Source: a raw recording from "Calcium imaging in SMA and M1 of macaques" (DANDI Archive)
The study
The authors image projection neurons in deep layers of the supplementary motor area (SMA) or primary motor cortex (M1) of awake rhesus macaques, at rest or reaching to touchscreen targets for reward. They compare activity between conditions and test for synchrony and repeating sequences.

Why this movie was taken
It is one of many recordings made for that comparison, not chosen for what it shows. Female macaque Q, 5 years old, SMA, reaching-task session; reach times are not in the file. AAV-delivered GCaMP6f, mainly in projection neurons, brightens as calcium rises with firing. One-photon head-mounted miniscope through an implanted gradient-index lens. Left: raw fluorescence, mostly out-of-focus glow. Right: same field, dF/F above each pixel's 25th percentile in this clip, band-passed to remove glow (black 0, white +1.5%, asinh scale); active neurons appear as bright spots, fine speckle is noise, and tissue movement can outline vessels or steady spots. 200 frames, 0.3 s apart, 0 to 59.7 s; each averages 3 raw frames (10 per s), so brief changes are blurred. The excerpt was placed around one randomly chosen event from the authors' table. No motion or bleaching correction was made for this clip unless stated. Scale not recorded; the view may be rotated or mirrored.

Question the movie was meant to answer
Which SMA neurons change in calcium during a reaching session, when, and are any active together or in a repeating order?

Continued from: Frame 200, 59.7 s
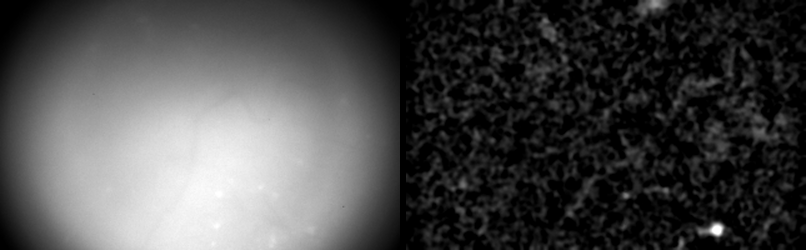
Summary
Deep-layer SMA projection neurons send motor output to M1, the striatum, brainstem and spinal cord. When they spike, calcium enters and GCaMP6f brightens, then dims over about a second. In this minute only a few labelled neurons were active at once, in two styles. Some showed brief transients that lost half their signal in 0.6 to 1.2 s, as in the neuron at 6.3 s, a lower-border cell at 22.2 s and the cell across the field at 38.7 s. Others stayed raised for seconds, probably through renewed spiking: the second outer edge neuron (16.8 to 27 s), the neuron beside the vessel's lower limb (28.2 to 36 s) and the upper-border neuron (43.8 to 52 s).

Sites were reused. The side neuron raised at 0.0 s fired again at 7.8 and 15.0 s, and the upper-border neuron raised at 0.0 s did so at 8.1 and 43.8 s. The lower-border cell active from 36.6 to 48 s produced the closing burst, and the 6.3 s neuron probably returned weakly at 54 s. Tissue shift of about a tenth of a cell-width mimicked activity on steadily fluorescent cells, notably beside the upper-border neuron at 2 to 6 s and 56 to 58 s, and around 11.4 s. A softened vessel did so at 46.8 to 48.9 s.

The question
The movie answers this partly. It shows which sites change and roughly when: besides the reused cells above, an inner edge neuron (15.0 s), a second outer neuron (16.8 to 27 s and 36.6 s), a lower edge neuron (38.4 to 47.7 s), the vessel-limb neuron (peak 33.0 s) and several separate lower cells (0.0, 14.7, 22.2, 26.1, 36.6 and 58.5 s). Some onsets nearly coincide: the side neuron with a lower spot at 7.8 and 15.0 s, when the inner neuron joined; three cells at 38.4 s; upper and lower cells at 43.8 s; and several at 53.7 s. Near-coincidences within 0.3 s were more common than expected when each cell's onsets were shifted in time (22 against about 13, p about 0.02). That excess was weaker without the 38.4 s event (p about 0.08), when the whole field briefly brightened, and was not clear at 0.6 s. Two orders recurred: the lower spot led the side neuron twice, and the lower edge neuron preceded the lower-border cell three times. The number of such repeats is within chance (p about 0.12). Without reach times, nothing can be tied to reaching, and 0.3 s averaging hides finer timing.

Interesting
1. Several edge neurons are packed together but fired differently: the outer and inner cells together at 15.0 s, a second outer cell in repeated bursts from 16.8 s, and a lower one mainly after 38.4 s. They may share some input without being locked together. Confidence is moderate, because the two outer sources overlap and could be soma and dendrite of one cell. Motion-corrected source separation and shuffled-time correlations over the session would test this.

2. Transients ranged from about one second to many seconds, with slow declines at the upper border (45.9 to 52 s). This could reflect tonic versus burst firing, perhaps between projection types, or differing calcium buffering. I am fairly sure of the durations, but not the cause. Simultaneous electrophysiology and retrograde labelling by target would help.

3. The brightest resting cells were mostly not the most active; the vessel-limb neuron at 35.1 s has no obvious raw spot. Strong expression may raise baseline, buffer calcium or mark unhealthy cells, or dF/F may simply understate changes over a bright baseline. Confidence is low to moderate. A static co-expressed red marker, plus later histology for nuclear filling, would separate these.

